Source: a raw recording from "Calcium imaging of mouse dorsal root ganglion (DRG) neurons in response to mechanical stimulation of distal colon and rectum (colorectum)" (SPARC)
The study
The authors record calcium signals in mouse dorsal root ganglia (DRGs) still connected to the distal colon and rectum (colorectum), to characterize how colorectal sensory neurons respond to mechanical and chemical stimuli and where they lie in the ganglia.

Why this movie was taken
It is one of many recordings, made so that responses could be compared across ganglia, animals and stimuli. Shown is the L6 DRG of a female mouse, 19.7 weeks, zymosan group, live ex vivo. VGLUT2 sensory neurons express GCaMP6f (brighter when calcium rises); widefield. The stimulus, read from the file name, is probably graded colorectal distension (steps from 15 to 60 mmHg); onset times are not recorded. Only a small share of a ganglion's neurons serve the colon. Top panel: fluorescence as deposited, reduced in size. Bottom panel: same field, aligned, each spot's rise over its baseline relative to its surroundings (black none, white 7%), lightly smoothed in space and time. It hides changes shared by the whole field; focus shifts, movement or drifting debris can also light it up, and rings or crescents are probably dust. 173 frames, one in 11 of 1900 kept, so brief events can be missed; no time stamps (complete recordings in this series last about 30 to 35 s). Scale not recorded.

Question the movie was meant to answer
Do any neurons in this ganglion change their calcium signal during the recording, and if so which, when and for how long?

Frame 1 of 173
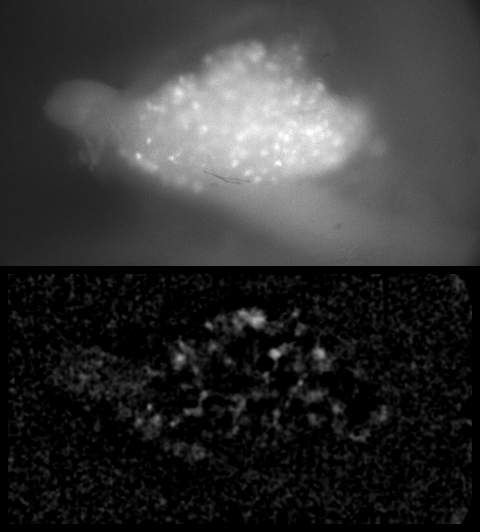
The L6 dorsal root ganglion is a packed cluster of sensory cell bodies, each sending one axon branch to the periphery and one to the spinal cord. VGLUT2 neurons, which include most glutamatergic sensory neurons, carry GCaMP6f here. When the colorectal wall stretches, mechanosensitive endings fire. Spikes reaching the soma open voltage-gated calcium channels, so calcium jumps quickly and is cleared over a second or so; GCaMP6f reports this as a sharp rise and slower fall. Graded distension, if that is the stimulus, should recruit low-threshold afferents first and high-threshold ones later. Zymosan, an inflammatory agent, is known from other work to sensitize colonic afferents.

For now the ganglion looks at rest. Many somata stand out against a hazy glow from deeper cells, but this brightness reflects resting calcium, indicator level and depth, so bright cells need not be firing. Over baseline, the neurons show only weak, scattered elevations: a broad patch in the upper lobe and a few compact, soma-sized spots in the middle. These could be spontaneous activity, but early bleaching or a slight focus offset is at least as likely. One frame cannot separate them; a neuronal response should appear as a discrete soma rising and falling alone.

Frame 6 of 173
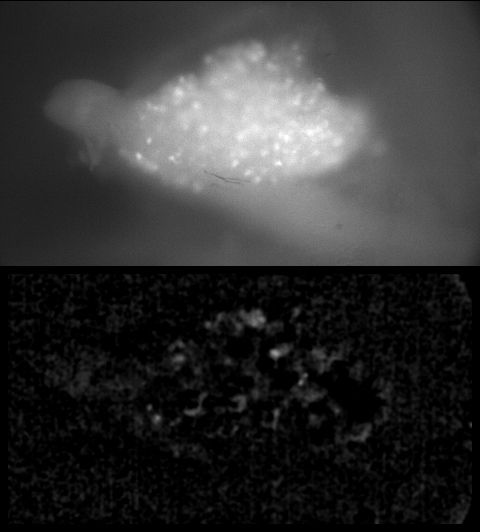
No neuron has begun a clear calcium response; the ganglion is settling from its starting state. Over about a second (if this recording lasted as long as others in the series), the weak elevations in the upper lobe, along the lower margin and in several mid-ganglion somata sink together and gradually. A soma clearing calcium after spikes just before recording could fade this fast, and the spot toward the tapered end, which nearly disappears, may have done so. But the mean fluorescence of the ganglion falls by more than 1% over the same frames, and the dim, rounded tissue beside it, which shows no distinct somata, fades too. Bleaching that differs from place to place is therefore the likelier cause.

One compact soma-sized spot in the middle outlasts its neighbours, but it was already raised and does not climb. A tiny pair of spots just beyond it strengthens slightly, too little to call firing. The curved streaks keep their shape and are more likely out-of-focus dust than active somata.

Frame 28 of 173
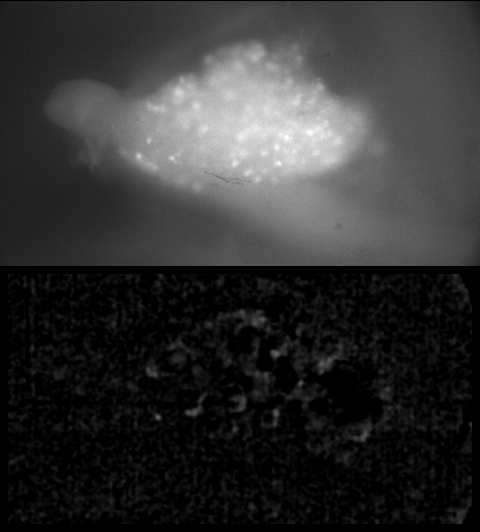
The first candidate calcium response, in a small patch of neurons near the end of the ganglion beside the dim, rounded tissue, is more likely local movement than firing. The patch brightens by 2 to 3%, holds for about a second and a half and has mostly faded by now, if the recording has the usual length. That time course would suit a brief burst of spikes followed by calcium clearance. But a neighbouring group of somata darkens by a similar amount as the patch brightens, as expected when adjacent bright and dim cells slide or tilt slightly. The ganglion as a whole stays still, so only this end seems to move. In another recording of this ganglion, with fluid flow along the colorectal lining, the same two sites trade brightness repeatedly, before the neurons there respond as well as during their response.

Elsewhere, no neuron joins in. The mid-ganglion spot and the tiny pair beyond it have weakened, favouring bleaching over firing, and the dust crescents persist. The ganglion is at rest, which gives a baseline for what follows.

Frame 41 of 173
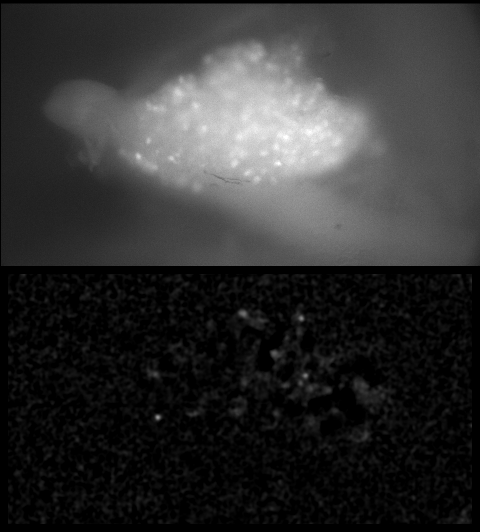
The colorectum is probably distended for the first time here, and the ganglion responds in two ways. After roughly seven seconds at rest (if the recording has the usual length), the whole ganglion is displaced over about half a second and does not spring back, as if its nerve were pulled by the stretched gut. At the same moment neurons begin to brighten. The clearest is a compact soma on the upper lobe, which climbs from baseline to about 4% within a second. Fluorescence across the tapered half rises by nearly 2%, while the half beside the dim, rounded tissue stays flat.

A simple shift would not brighten one half and spare the other, so calcium entry is probable, although tilt or refocusing could add to it. A soma that responds to the first step would be a low-threshold afferent.

The patch beside the rounded tissue flares again just before the shift and vanishes as it completes, which again suits movement. The tiny mid-ganglion pair and a spot near the lower margin were already visible, so their slight strengthening may only reflect the new position. The crescents and dark zones change because the tissue has moved.

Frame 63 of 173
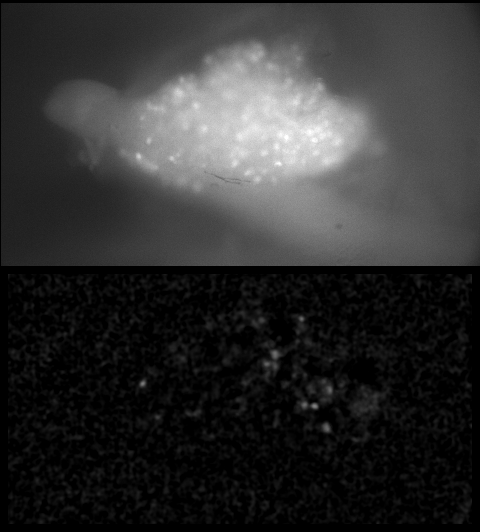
Several neurons hold raised calcium while the ganglion stays displaced, as low-threshold afferents would during a held distension. Over about four seconds, if the recording has the usual length, a soma in the mid-ganglion cluster and one of an adjoining pair toward the tapered end climb to 6 or 7% above rest. The upper-lobe soma that rose first reaches nearly 6% and then sags, as an adapting afferent would. The tapered half levels off about 3% up. The ganglion keeps creeping a little, so displacement may contribute to the slow climbs; yet the half beside the dim, rounded tissue is carried along too and does not brighten.

Other changes are weaker evidence. Another upper-lobe spot, the tiny mid-ganglion pair and the lower-margin spot fade from elevations present at rest, probably through bleaching and the changed position. A compact spot appears beside the rounded tissue, where local movement is common.

In the last few frames the whole field dims by 2 to 3%, tissue-free background included. That is a brief drop in illumination, not a shared fall in calcium. The ganglion also starts to swing back.

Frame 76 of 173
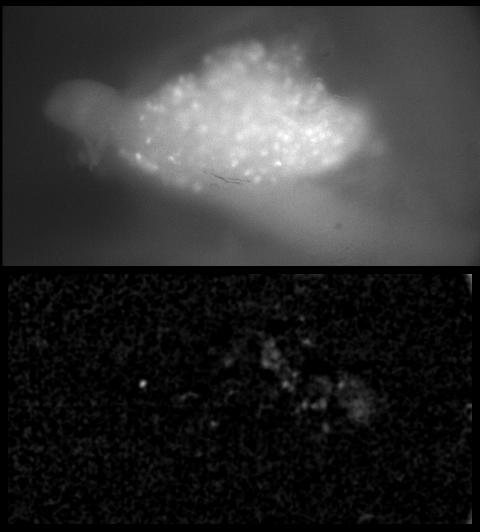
The first distension is probably released and a second one begins. The ganglion swings most of the way back within about half a second, and the raised somata then fade over the next second and a half, if the recording has the usual length. The tapered pair, the mid-ganglion soma and the upper-lobe soma lose most of their signal, and the tapered half returns to its resting level. The tissue moves first and the fluorescence lags behind it, which suits calcium clearance better than displacement, though the illumination dip blurs the start of the fall. The crescents strengthen because the tissue is back near its resting place.

Less than two seconds after the release the ganglion is displaced again, further than before. The tapered half brightens by about 4% in under a second, and the pair there and the mid-ganglion cluster climb with it. Repeated activation of the same sites is what graded distension should produce.

The patch beside the dim, rounded tissue flares with the return swing, again like local movement. The compact spot next to it does not fade on release, so it does not follow the stimulus. One soma near the lower tapered margin also stays up and dims only slowly.

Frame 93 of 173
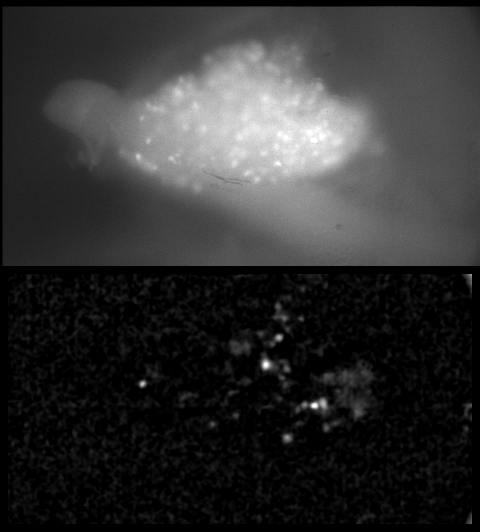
The second distension, probably at higher pressure, drives more neurons and drives them harder. Two adjoining somata toward the tapered end reach about 10% above rest within a second and a half of the ganglion's new displacement, then hold 11 to 13%, if the recording has the usual length. The mid-ganglion soma climbs to about 12%, roughly double its level in the first step. This fast rise and plateau suit continued firing of slowly adapting afferents.

Other somata join that stayed silent in the first step. One just above the mid-ganglion soma, at the base of the upper lobe, climbs to nearly 6%; one near the lower margin rises slowly to a similar level, and two further up the lobe begin weakly. These may be higher-threshold afferents. In mouse colorectum, high-threshold muscular afferents respond from 30 mmHg but not at 15 mmHg (PMC6513768).

The ganglion hardly moves during this plateau, so the continuing climbs are not displacement. The paired tapered somata, the mid-ganglion soma and the one above it also brighten in a separate recording of this ganglion during mucosal flow, when it stays almost still. That makes them responsive neurons. The glow around the tapered somata is up by 5%, probably from many deeper or crowded cells.

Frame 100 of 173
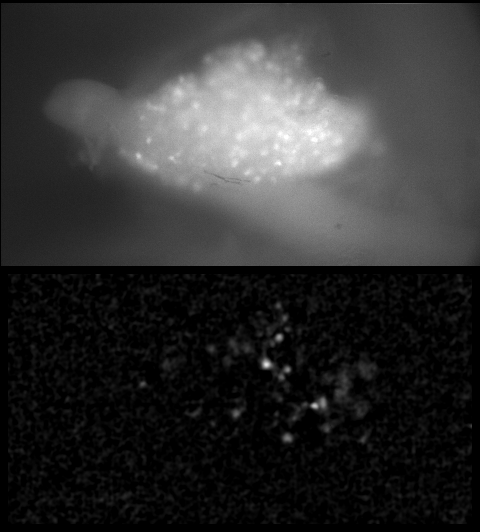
The responding neurons keep their calcium high until the distension is probably released at the end of this interval. The tapered pair, the mid-ganglion soma, the soma above it and the one near the lower margin hold their plateaus, giving a response of about five seconds, if the recording has the usual length. That matches the five-second pressure steps used in an earlier study of this preparation (PMC6513768). Continued firing against continued clearance would hold such a plateau.

The ganglion then snaps back within about half a second. At that point the somata have lost only part of their signal: the mid-ganglion soma is still about 11% above rest and the tapered pair about 9%. If position alone had made them bright, they should have dimmed as fast as the tissue moved. The glow at the tapered end fades with the same delay, so it too is probably largely calcium, although tilt may shape it.

The compact spot beside the dim, rounded tissue behaves differently. It began dimming well before the release, so it does not follow the step. A small soma beside the mid-ganglion one holds its level and stands out more as its surroundings fade.

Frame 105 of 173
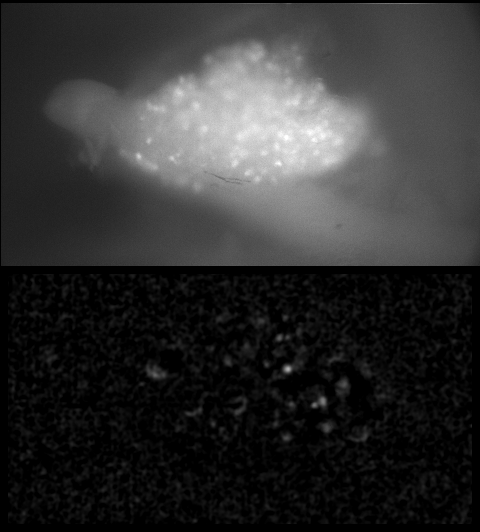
The neurons clear calcium after the probable release of the second distension. The ganglion is already back and nearly still, yet over about a second, if the recording has the usual length, the mid-ganglion soma falls from about 11 to 4%, the tapered pair from about 9 to 6% and the soma above the mid-ganglion one from 5 to under 2%. The lower-margin soma and the tapered-end glow sink with them. Half of each signal is gone roughly 0.6 to 0.9 s after the tissue returned. This shared, delayed decline is what GCaMP6f should show once firing stops, and displacement alone would not produce it.

The small soma beside the mid-ganglion one is the exception. It stays 5 to 6% above rest while the tissue around it dims, so it stands out as the strongest spot without climbing itself. It may keep firing after the stimulus or clear calcium more slowly.

The crescents sharpen because the tissue lies near its resting position again. The patch beside the dim, rounded tissue flares while its neighbours darken, repeating the local movement seen earlier.

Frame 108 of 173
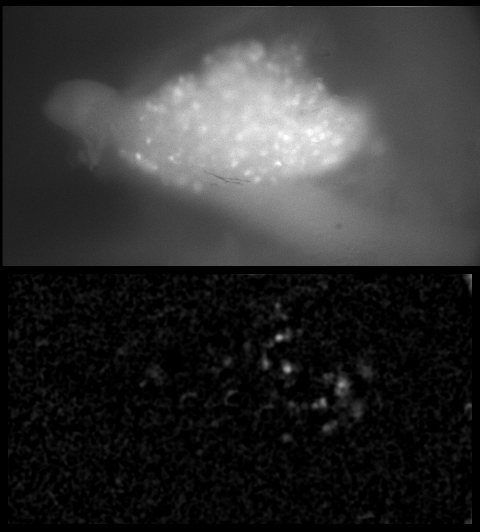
A third distension probably begins. The ganglion is displaced again over about half a second, and neurons that responded before start to brighten with it. The onset comes about seven seconds after the previous one, the same spacing as between the first two, if the recording has the usual length. Such regular repetition points to a timed stimulus rather than spontaneous gut movement or random drift.

The elongated spot that reappears in the middle is the same mid-ganglion soma that responded in the earlier steps, now 7% above rest. The brightening soma at the base of the upper lobe is the one just above it, up from under 2 to more than 4%. The tapered half gains about 2%. Because these rises start with the jump, their onset alone cannot separate calcium from movement; their return at the same sites supports firing. The small mid-ganglion soma was still raised and climbs further, while the tapered pair had not fully recovered when the new rise began.

The crescents reverse their curvature because they are dust held fixed in the optics while the tissue slides beneath them. The patch beside the dim, rounded tissue drops out as the ganglion moves, as before.

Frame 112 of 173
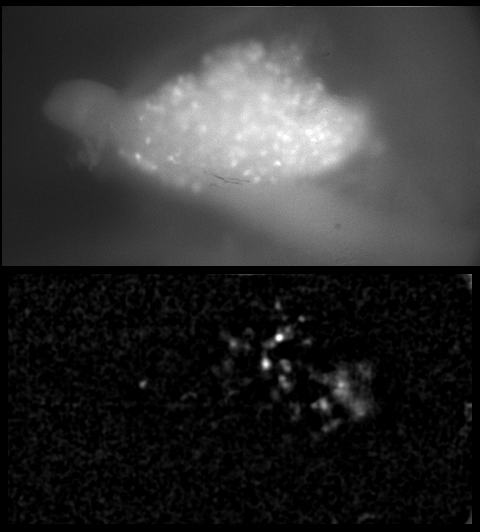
The third distension, probably, drives most of the responding neurons to a plateau. Over roughly three quarters of a second, if the recording has the usual length, the mid-ganglion soma climbs from about 7 to nearly 14% above rest and the tapered pair to 9 and 12%. The soma at the base of the upper lobe goes from 4 to 10%, about twice its level in the previous step. A stronger response in the same cell at a later step is what a pressure-encoding afferent should give. The ganglion has already stopped moving, so this rise continues without further displacement.

The tapered-end glow rises to about 6% above rest and spreads across somata and the gaps between them. Blurred light from many active cells at different depths would look like this. The somata are slightly less distinct there, so some refocusing may add to it.

The small mid-ganglion soma seems to weaken and break into lobes, but its own fluorescence rises to about 8%; its surroundings brighten more and hide it. The upper-lobe soma that led the first step brightens again, to about 4%, while the lower-margin soma reaches only 3%, half its level in the second step.

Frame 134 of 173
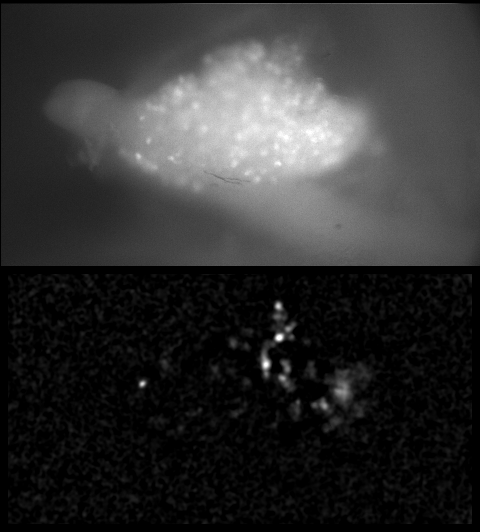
The neurons answer a held stimulus each in its own way. For about four seconds, if the recording has the usual length, the ganglion stays in one displaced position, so these differences cannot come from the whole ganglion moving. The soma at the base of the upper lobe holds about 10% above rest and the mid-ganglion soma about 13%, like slowly adapting afferents. A soma near the top of the lobe climbs steadily from about 3 to 6%. The one that led the first step sags from about 5 to below 3%, and the lower-margin soma returns almost to rest, both as adapting afferents would. The tapered half stays nearly 6% up, while the half beside the dim, rounded tissue remains flat.

In the last frame the ganglion has swung back, probably because the distension was released, yet the main somata are still as bright as before. Their brightness is therefore not tied to tissue position, which is strong support for calcium.

The curved tail on the mid-ganglion soma is probably neighbouring cells or slight misregistration. The compact spot beside the rounded tissue brightens in mid-step rather than at its onset; it lies where tissue moves locally, so it stays doubtful.

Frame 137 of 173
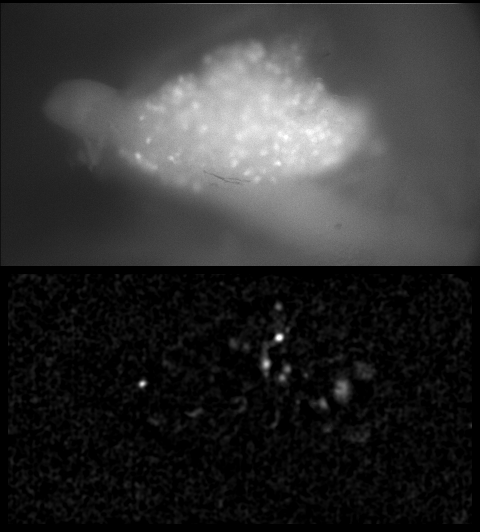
The neurons begin clearing calcium after the probable release of the third distension. The ganglion has already returned and stays still, while within about half a second, if the recording has the usual length, the mid-ganglion soma falls from 13 to under 10% above rest and the tapered pair from about 9 and 10% to 5 and 7%. The tapered-end glow shrinks to a notched oval and another upper-lobe spot dims with them. Somata and glow fall together because the stimulus ended for all of them, and they do so after the movement, as falling calcium should. The crescents reappear because the tissue is back near its resting position.

The strong soma at the base of the upper lobe also loses signal, from about 10 to 8%, though it is so far above its surroundings that it still looks fully bright. Its slower fall suggests continued firing or slow clearance.

The compact spot beside the dim, rounded tissue does not fall at all, so unlike the others it is not following the stimulus. The lumpy signal beside the mid-ganglion soma resolves into two soma-sized spots as the haze fades, without new recruitment.

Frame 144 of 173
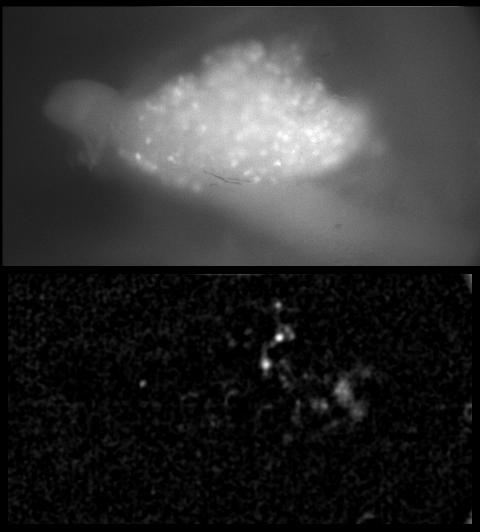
Calcium clearance runs on for less than a second, and then a fourth distension probably begins. By its lowest point the mid-ganglion soma is about 7% above rest, the tapered pair about 3% and the tapered half as a whole close to rest. The soma at the base of the upper lobe has fallen only to 6%, more than half its previous plateau, so it keeps firing between steps or clears calcium slowly. In the gap before the third step it had recovered much further.

The ganglion is then displaced again, once more about seven seconds after the previous onset if the recording has the usual length. Within two or three frames the mid-ganglion soma, the tapered pair, the glow around them and the upper-lobe soma all turn upward. The joint recovery is the shared response to a new step; the shift adds the altered crescents and blurs neighbouring spots into a smear.

The compact spot beside the dim, rounded tissue fades right through this onset while others rise. Local movement or unrelated activity explains it better than distension.

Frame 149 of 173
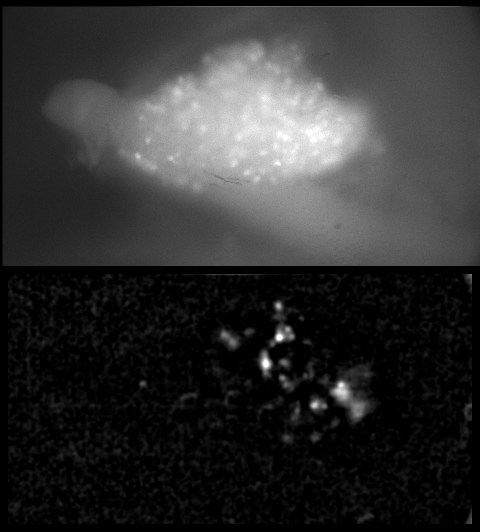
The fourth distension, probably the strongest, brings most responding neurons to their highest calcium yet. Over about a second, if the recording has the usual length, the mid-ganglion soma climbs to about 16% above rest, the tapered pair to 12 and 13% and the soma at the base of the upper lobe to 12%. The tapered half as a whole reaches about 7%, against roughly 3, 5 and 6% in the earlier steps. An ordered increase like this is expected if pressure rises step by step. The ganglion is displaced hardly further than in the third step, so movement does not explain the larger response.

An elongated patch on the upper-lobe shoulder now joins more clearly, and faint somata near the lower margin return. Within the tapered-end glow one soma-sized spot sharpens, probably one strongly active cell among many blurred ones. The mid-ganglion soma looks stretched, perhaps because a neighbour fires beside it or the tissue is slightly misregistered.

The compact spot beside the dim, rounded tissue keeps fading through the step, so it is not a distension response.

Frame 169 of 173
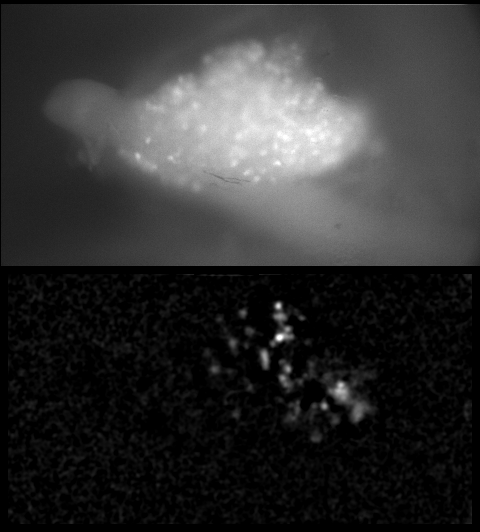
The neurons hold, adapt or keep climbing through a sustained stimulus while the ganglion stays nearly still. Over about four seconds, if the recording has the usual length, the brighter of the two touching tapered somata falls from about 13 to just under 10% above rest. It seems to fade almost to baseline only because the tissue around it is raised too; its partner holds near 12%. This is the same soma that gave the fast rise in the second step, and its partial decline suits an adapting afferent that still fires. The mid-ganglion soma sags from 16 to 11% and the lower-margin soma from 4 to under 2%. Two others, near the top of the lobe and beside the mid-ganglion soma, gain slightly.

The soma at the base of the upper lobe stays between about 10 and 12%. Across these cells the mix of steady, adapting and slowly building calcium cannot come from one shared shift.

Faint spots along the upper lobe emerge gradually and remain uncertain. In the last frame the ganglion starts swinging back and the crescents fade, which probably marks the release of the distension.

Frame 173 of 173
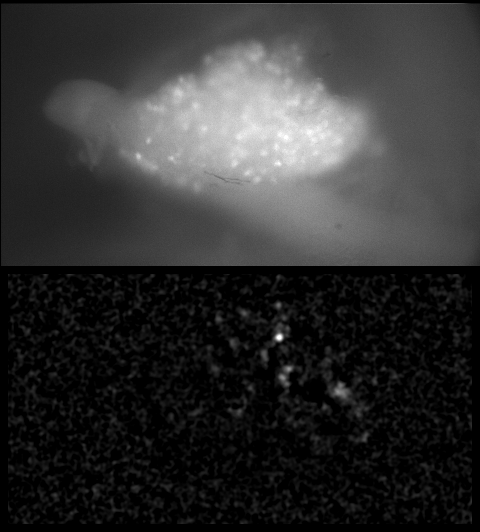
The recording ends as the neurons clear calcium after the probable release of the fourth distension. The ganglion is back within about half a second. By the last frame the mid-ganglion soma has fallen from 11 to 6% above rest, the tapered pair from about 10 and 12% to 5%, and the tapered-end glow to less than half of its plateau. Somata and glow fade together because the stimulus has ended for all of them, at much the same pace as after the earlier steps. None has time to return fully to rest. The last frame is noisier, perhaps because smoothing has fewer frames there.

The soma at the base of the upper lobe still looks fully bright, but it too has dropped, from about 10 to 8%. It recovered well after the second step and only partly after the third, so its calcium seems to outlast the stimulus more as the steps grow. Continued discharge or slower clearance after heavy calcium entry could do this. The two mid-ganglion somata beside the rod also persist partly.

The same somata have now risen and fallen in repeated steps, which identifies them as responding neurons.

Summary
The L6 ganglion houses sensory somata whose peripheral axons include a minority serving the colorectum. Stretch-evoked spikes should open calcium channels in the soma, and GCaMP6f reports the rise. Times below assume a 30 to 35 s recording.

The ganglion rests for about 7 s while its fluorescence bleaches slightly. It is then displaced four times, at frames 37, 72, 107 and 142, exactly evenly spaced about 7 s apart. Each displacement lasts about 5 s and is followed by a return of nearly 2 s. This is the pattern expected of four distension steps pulling on the nerve; 15, 30, 45 and 60 mmHg for 5 s each were used in an earlier study of this preparation (PMC6513768). Somata in the middle, the upper lobe and the tapered half brighten at each step they respond to, hold or adapt, and fade after release. The tapered half as a whole rises by roughly 3, 5, 6 and 7%, while the half beside the dim, rounded tissue stays flat.

Movement contributes, but does not explain the responses. The tissue returns within about half a second, whereas signals need another half second or more to lose half their height. Many of the same somata also brighten during mucosal flow in another recording of this ganglion, when it hardly moves. The crescents are dust, and the flaring patch beside the rounded tissue is local movement.

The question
Yes. At least ten somata change their calcium signal in step with four probable distensions. From the first step (frames 37 to 63) respond an upper-lobe soma, a mid-ganglion soma and one of a pair toward the tapered end, at about 5 to 7% above rest. In the second step (72 to 98) the tapered pair reaches 11 to 13% and the mid-ganglion soma 13%. A soma at the base of the upper lobe, others higher in the lobe and one near the lower margin join. The third (107 to 134) and fourth (142 to 169) steps reactivate most of them, with up to 16% in the mid-ganglion soma. Most decline within one to two seconds of release. Exceptions are the soma at the base of the upper lobe, which recovers only partly after the third step, and a small mid-ganglion soma, which outlasts the second. Pressure was not logged, so the link to distension is inferred. The diffuse tapered-end glow may include some tilt or refocusing. A compact spot beside the rounded tissue brightens twice but does not follow the steps.

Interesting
1. Neurons seem to be recruited by threshold: some respond from the first step, others only from the second. The soma at the base of the upper lobe is silent in the first step here, yet responds to the first step in another distension recording of the same ganglion. Its threshold may therefore shift with history or inflammation; intracolonic zymosan is known to make mice hypersensitive to distension (PMC3477568). Confidence in the recruitment order is moderate, in its cause low. Repeated logged pressure series, in shuffled order and with saline controls, would test this.

2. That same soma falls almost to rest after the second step but keeps more than half its signal after the third. It could discharge on after strong stretch, or clear a large calcium load slowly. Confidence in the lingering signal is high, in its cause low. Electrical recording from the soma during and after each step would separate the two.

3. Several somata respond to both distension and mucosal flow, as muscular-mucosal afferents do, whereas the upper-lobe soma that leads the first step shows no clear flow response. Responses concentrate in the tapered half; in other L6 ganglia high-threshold muscular afferents cluster caudally (PMC6513768), but which end is caudal here is not recorded. Confidence is moderate. Marking the ganglion's orientation, and adding a calcium-insensitive fluorophore to subtract movement, would test it.

